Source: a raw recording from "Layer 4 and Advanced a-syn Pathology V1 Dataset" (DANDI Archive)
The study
Alpha-synuclein preformed fibrils, which seed Lewy-like aggregates, were injected into mouse primary visual cortex (V1), and neuronal calcium was imaged there in vivo months later. This recording is from the advanced-stage group (Thy1-jRGECO1a mice, 11-13 months after injection).

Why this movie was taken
It is one of many runs collected to follow V1 activity; nobody chose it for what it shows. It is a run at 11 months labelled DG, read as drifting gratings; stimulus times are not stored. The file does not say whether this mouse got fibrils or was a control. Two-photon imaging of jRGECO1a, a red calcium indicator in excitatory neurons that brightens when they fire; it does not label aggregates. Left: fluorescence. Right: same field, rise above each pixel's 30th percentile in the clip, 0% (black) to +56% (white); fine speckle is noise, embossed edges are tissue motion. 150 frames, 0 to 59.6 s, from raw frames 501-1100 of 1500 (10 Hz), 4 averaged per frame, rigidly aligned, smoothed in time and space. Bleaching not corrected. Scale not recorded; view may be rotated or mirrored.

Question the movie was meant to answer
Which cells or regions in this field change in calcium signal during the run, when, and do they change together or separately?

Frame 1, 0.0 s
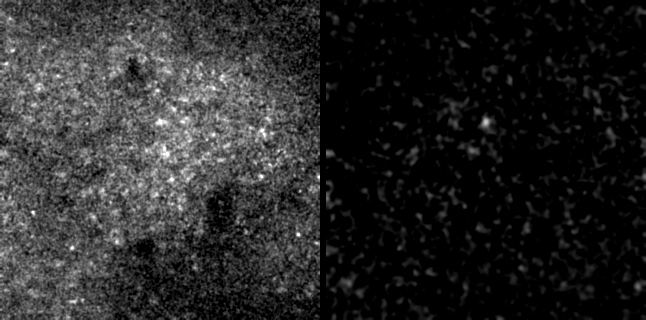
This is excitatory circuitry in mouse V1, where pyramidal cells carry jRGECO1a. When one fires, voltage-gated channels admit calcium, the indicator binds it and brightens, and the signal then decays as calcium is pumped out and unbinds. In four Thy1-jRGECO1a lines, grating responses fell by half in 0.1 to 0.2 s (PMC6181368), so the 0.4 s frames, each blended with its neighbours, blur firing times more than the indicator does. In healthy V1, a drifting grating drives neurons tuned to its orientation and direction, so only subsets should respond strongly together, while the neuropil, which pools many inputs, responds more reliably than single cells (PMC5519560). Seeded alpha-synuclein could disturb that by impairing synapses, but this mouse's treatment is unknown and aggregates are unlabelled, so the run can show activity, not its pathological cause.

The tissue is mostly quiet at the start. Fluorescence comes largely from a diffuse, grainy mesh, probably dendrites and axons packed as neuropil, studded with small bright points; few cell bodies can be outlined in a single noisy frame. The unlabelled dark patches are probably blood vessels or their shadows, which would also dim the tissue beneath them.

One compact site near the middle is clearly above its own baseline and coincides with a bright spot in the fluorescence, so a single soma or process is probably already active or recovering from earlier firing. A fainter rise lies close by, but one frame cannot show whether the two are linked. Elsewhere the signal is no more than noise, with no sign of a population-wide response.

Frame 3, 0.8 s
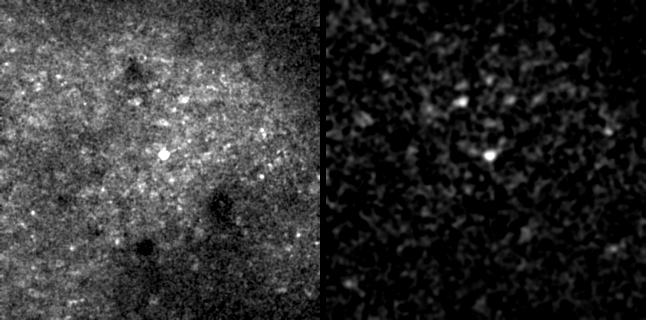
Calcium falls at one site as it rises at others. The compact site active at the start is weaker by 0.4 s and nearly gone now, a fall that fits the indicator clearing after earlier firing. Meanwhile, two other sites rise over the same two steps: one just beyond it, now the strongest in the field and matched by a brightened, rounded spot in the fluorescence, and a second on the side toward the upper dark patch. Each is probably a small soma or a dendrite in cross-section whose neuron fired in this interval. Their similar timing could reflect shared input, but 0.4 s sampling cannot establish it, and nothing shows activity travelling from one site to the next.

A weak, patchy rise also spreads across the surrounding neuropil, perhaps from many subthreshold or sparse inputs. The grainier look of the dark patches and fine points at 0.0 s comes from lighter averaging of that frame, so it gives no reason to suspect that the tissue moved.

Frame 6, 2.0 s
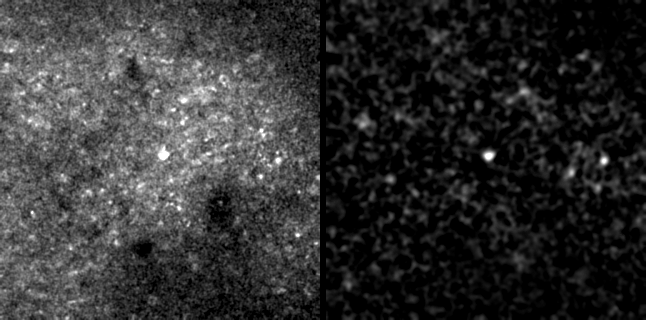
The active sites now separate in time. The central structure keeps its calcium high throughout, strongest at about 1.2 to 1.6 s and slightly smaller by 2.0 s. Since jRGECO1a clears in well under a second after a brief burst, its neuron has probably kept firing rather than spiking once. The site toward the upper dark patch, which rose with it, dims by 1.2 s and is essentially gone by 1.6 s, as expected if its firing stopped early. The two may have shared an onset, but not a sustained drive, which weakens the idea of one common input.

A third site, off to the side of the central one, is faint at 1.2 s, strong by 1.6 s and persists, and a weaker neighbour joins it at 2.0 s. They could be separate cells or parts of one dendrite. The surrounding tissue holds its position and detail, so these later arrivals are probably activity rather than structures coming into focus. The surrounding neuropil shows only weak, patchy rises.

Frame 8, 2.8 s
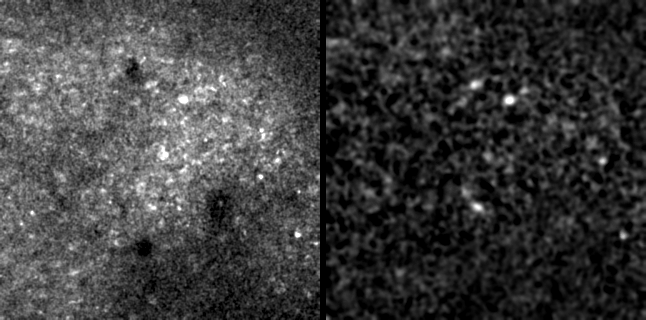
V1 enters a broad calcium rise, and activity moves to a different set of cells or processes within it. The neuropil, steady until 2.0 s, lifts across the whole field at 2.4 s and reaches about 7% above baseline by 2.8 s, as expected if many fibres receive shared input. Meanwhile the central structure weakens, to about half its former calcium by 2.8 s but not yet to baseline, so its firing has probably slowed or stopped just as the shared rise begins.

A rounded structure beyond it, on the upper dark patch's side of the field, weakly raised since 0.8 s, jumps at 2.4 s and is brightest by 2.8 s, probably a small soma or thick dendrite firing repeatedly. A weaker neighbour was already slightly raised at 2.0 s and is fading by 2.8 s, so the pair do not follow one time course. An elongated site between the central structure and the lower dark patches starts at 2.4 s and strengthens; another beside the upper dark patch begins faintly at 2.4 s and is clear at 2.8 s. The side site outlasts its neighbour but weakens. The sites therefore share a roughly common window, with individual onsets and decays.

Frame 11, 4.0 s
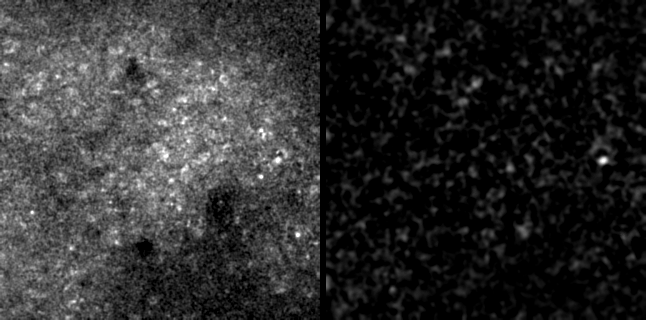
The broad calcium rise ends and most of its active sites fall silent, while one builds. The neuropil is still high at 3.2 s and back near baseline across the field by 4.0 s, so the shared input probably lasted little over a second. The rounded structure, strongest at 2.8 s, is dimmer by 3.2 s and nearly at baseline by 3.6 s, a fall consistent with calcium clearing after firing stops; the elongated site fades over the same steps. The central structure's remaining signal is gone by 4.0 s. The structure beside the upper dark patch peaks at 3.2 s, then declines more slowly and is faint at 4.0 s, with a weaker neighbour following a similar course, perhaps through shared input or as part of one cell.

The side site runs opposite to the rest: weakest at 2.8 to 3.2 s, it strengthens from 3.6 s and is the field's only strong signal by 4.0 s, probably renewed firing. In the fluorescence it is a bright spot on the rim of a tiny dark centre. Because it climbs as the neuropil falls, it is being driven separately from the shared input.

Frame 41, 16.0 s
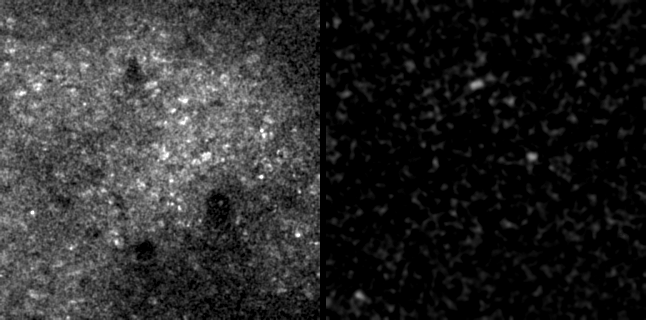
V1 settles into broad, brief calcium rises about 4 s apart, with individually timed firing between them. After the rise at 2.8 s, the neuropil peaks again near 6.8, 10.8 and 15 s, each time about 9 to 10% above baseline and over within a second or so; a weaker rise falls near 9 s. So regular a rhythm favours a repeating drive such as grating trials. At 10.8 to 11.6 s a line of sites through the middle joins in, including the central structure weakly.

Other sites keep their own time. The side site's close neighbour is strong at 6 to 7.2 s while the side site is silent, and the two overlap near 8 and 12 s, so they are probably separate cells or processes. A spot beside the smaller lower dark patch is intense from 8.8 to 10.0 s. A spot nearer the middle lights up at 13.6 s, peaks near 14.0 s and is gone by 15.2 s.

At 16.0 s the neuropil has collapsed and three separated spots stand out above a quiet field. One is the structure beside the upper dark patch, raised at 4.0 s too, so its neuron has probably fired again.

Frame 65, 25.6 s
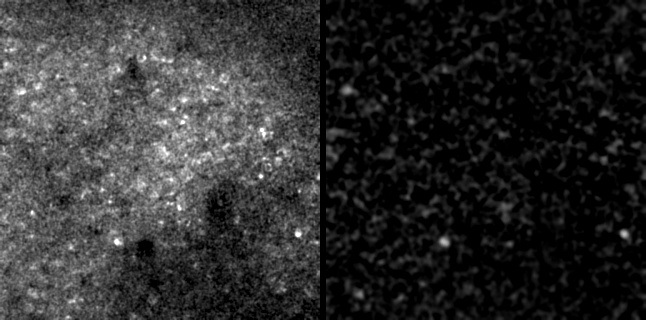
V1 keeps its roughly 4 s rhythm, with broad calcium rises peaking at 18.8 and 22.8 s. The structure beside the upper dark patch outlasts the other two sites of 16.0 s, fading after 16.8 s. The 18.8 s rise lifts neuropil across the field and recruits several sites, one of which peaks late, at 19.6 s. At the next rise the neuropil lifts from 22.4 s and stays high to 23.2 s, when several separated sites stand well above it, including a cluster near the middle and the central structure. They have largely faded by 24.0 s, as after a brief burst. Shared input, probably a repeated stimulus, seems to recruit a different subset each time, as orientation-tuned neurons would. Their large, local rises make a simple brightness change unlikely, and tissue detail stays steady.

Sparse firing then resumes between rises. The bright spot beside the smaller lower dark patch, active at 8.8 to 10.0 s, fires again at 25.2 s and is slightly weaker by 25.6 s, when a distant spot near the field's edge joins it. A weaker site active at 16.0 s is also raised again, so membership partly recurs.

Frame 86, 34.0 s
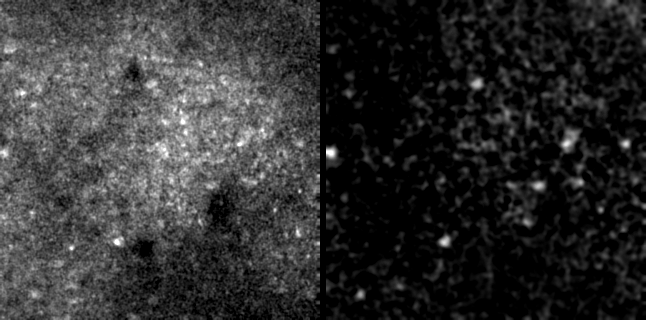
V1 produces two strong rises on its 4 s rhythm, at 27.2 and 30.8 s, and then an extra, larger one at 32.8 s that breaks it. Several bright sites join the first, including the structure beside the upper dark patch, and the spot beside the smaller lower dark patch follows at 27.6 s. Around the second, a site at the field's edge is bright at 30.0 to 30.4 s, and a close pair, perhaps parts of one dendrite, is active at 31.2 to 31.6 s and fading by 32.0 s.

The neuropil, still partly raised, lifts again at 32.4 s and peaks at 32.8 s, about 13% above baseline, as the smaller-patch spot reaches high calcium. The tissue plane shifts at the same moment: from 32.4 s fine bright points vanish and rounded structures appear, and the change persists. A movement of the animal with its arousal is a plausible cause of both. The neuropil has collapsed by 34.0 s while the shift remains, so the shift alone does not explain the rise.

Several sites outlast the neuropil, among them the smaller-patch spot and an elongated one. Continued firing may contribute, but those that appeared with the shift may simply have come into view.

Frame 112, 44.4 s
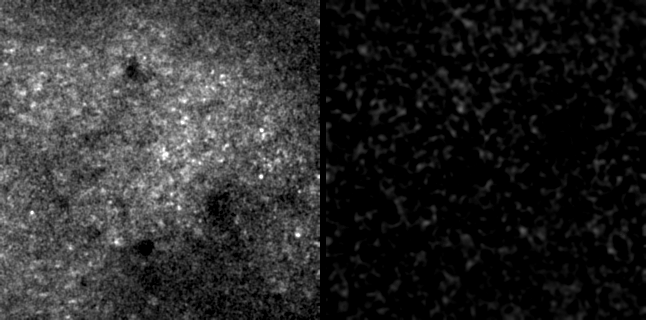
V1 returns to its 4 s rhythm, with broad calcium rises at 35.2, 38.8 and 42.8 s, and some neurons fire through the quiet phases between them. The first comes while the shifted tissue plane is still settling. At 36.8 to 37.6 s the neuropil is low, yet several scattered sites are bright, including a ring-shaped cell beside the upper dark patch and the spot beside the smaller lower one.

The central structure starts to rise at about 38.8 s and by 40.4 s far outshines the field, tapering on one side as a small soma with a dendrite might. It stays strong to 41.6 s, probably through repeated firing, then drops sharply by 42.0 s. Meanwhile a spot nearer the larger lower dark patch fades by 41.2 s and another beyond it is bright from 41.6 to 42.0 s, so their neurons are not firing in step.

The neuropil lifts at 42.4 s and peaks at 42.8 to 43.2 s. The central structure brightens again with it, and a few other sites join, suggesting that shared drive re-excites a recently active cell. All have largely collapsed by 44.0 s, and by 44.4 s no site stands out. Overall fluorescence has not declined, so this quiet is not bleaching.

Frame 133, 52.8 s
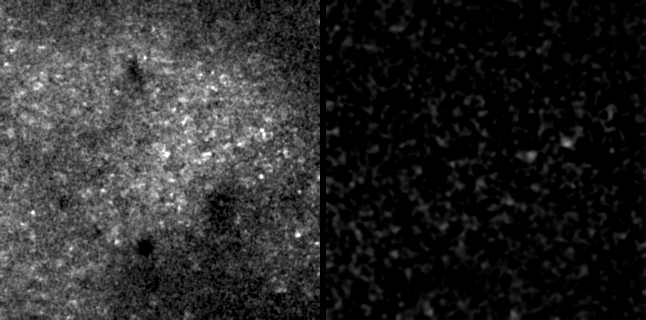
V1 goes through two more broad calcium rises on its 4 s rhythm, peaking at 47.2 and 51.2 s, and neurons join and leave at different times. Between them firing is sparse: the spot beside the smaller lower dark patch fires alone at 45.2 s, and a ring-shaped cell beside the upper dark patch outlasts the first rise, brightest at 47.6 s. Activity is minimal from 48.8 to 49.6 s.

The neuropil is raised by 50.4 s, is high across the field at 50.8 to 51.2 s, and has largely fallen by 52.0 s. A site at the field's edge is active early and fading by 51.6 s, just after the central site that was active at the very start of the clip peaks at 51.2 s and as the smaller-patch spot reaches its height. Shared drive probably brings each neuron to threshold at a different moment.

Two sites near the larger lower dark patch dominate at 52.0 s as the neuropil fades, and both are weak by 52.8 s. They were active separately before, one at 14.0 s and the other at 16.0 s, so they are probably different cells or processes with partly shared input rather than parts of one cell.

The steady 4 s spacing favours a recurring stimulus such as grating trials over spontaneous arousal.

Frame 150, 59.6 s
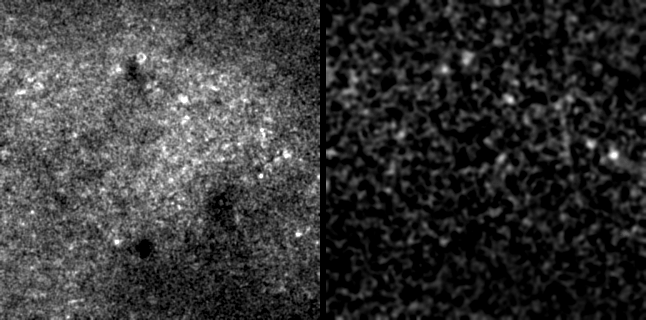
V1 continues its 4 s rhythm to the end, with a modest broad calcium rise at 54.8 to 55.2 s and a larger one at 58.8 s. The first is only about 6% above baseline, yet it arrives on time, so the size of the shared response varies more than its timing. The spot beside the smaller lower dark patch leads it, already strong at 54.0 s. At 55.6 s several scattered sites stand above the falling neuropil, and most have faded by 56.0 s, as after a brief burst.

During the lull, a bright spot near the field's edge stays active from 56.4 to 57.6 s while its surroundings are quiet, so its neuron fires outside the shared events. The neuropil then climbs from 58.0 s, peaks at 58.8 s and is falling by 59.6 s. The smaller-patch spot rises moderately with it from 58.4 s.

At 59.6 s separate sites remain or emerge, including the side site's neighbour, the rounded structure, and two beside the upper dark patch. One of these is the ring-shaped cell active at 37.6 and 47.6 s, probably a small soma with indicator excluded from its nucleus. Shared drive therefore seems to overlie individually timed firing.

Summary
Excitatory V1 neurons combine a shared, rhythmic calcium rise with individually timed firing. The whole field brightens by about 6 to 13% fifteen times, near 2.8, 6.8, 10.8, 15, 18.8, 22.8, 27.2, 30.8, 35.2, 38.8, 42.8, 47.2, 51.2, 55 and 58.8 s. Each event lasts a second or two. A weak extra rise falls near 9 s, and a large one at 32.8 s begins as the tissue plane shifts, perhaps with a movement of the animal.

Each beat recruits a different set of compact sites, probably small somata or processes; tiny rings with dark centres, probably somata, can be made out across the field. Of the site peaks detected, 58% fall within about 1.2 s after a beat begins to peak, against 30% expected by chance. Others fire in the gaps: the central structure at 0.8 to 2.0 and 40.0 to 41.6 s, and the spot beside the smaller lower dark patch at 8.8 to 10.0, 25.2 and 45.2 s. Since the indicator falls by half in 0.1 to 0.2 s in Thy1 lines (PMC6181368), signals lasting a second or more probably mean repeated firing.

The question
The movie answers this largely. The neuropil across the field changes together, about every 4 s. Compact sites join selectively, clearly at 23.2, 27.2, 42.8 to 43.2 and 50.8 to 51.2 s. Separate activity is clear at 4.0 s (side site), 16.0 s (three sites), 36.8 to 37.6 s (several scattered sites) and 40.4 to 41.6 s (central structure). By 44.4 s almost nothing is active. Adjacent sites can differ: the side site and its neighbour alternate near 4 to 7 s. Bleaching is negligible, and tissue detail is steady except from 32.4 to about 37 s, when new sites may have come into view. Stimulus times are missing and treatment is unknown, so tuning cannot be assigned and no synuclein effect can be judged.

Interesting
1. The neuropil's rhythm is 4.0 s, probably grating-evoked. Another grating run from this mouse has the same period at a similar phase from its start, runs from other mice carry it more weakly, and this mouse's spontaneous run shows almost none. The rise scales with local fluorescence, which argues against monitor light leaking in. Neuropil in mouse V1 responds reliably to gratings (PMC5519560). Confidence is high for the rhythm and fairly high for the cause; stimulus logs would settle it.

2. The set of active sites tends to repeat after 32 s, or eight beats, better than at other lags. One site is strong at 11.2, 23.2, 31.2, 43.2 and 55.2 s, always on or just after a beat. Eight grating directions shown in a fixed order would do this. Only seven beat pairs can be compared, so confidence is moderate. The central structure's strong firing between beats does not repeat this way and may be driven locally.

3. Some fine points stay bright throughout and rise little with the beats. jRGECO1a accumulates in lysosomes as unresponsive puncta (PMC4846379), also in Thy1 lines (PMC6181368); lipofuscin, common in ageing cortical neurons and other cells (PMC10067636), is an alternative. Bright is not always inert: the point near the field's edge fires strongly at 26.0, 42 and 56.8 s. Confidence is moderate; spectral imaging and histology, including for phosphorylated synuclein, would help.

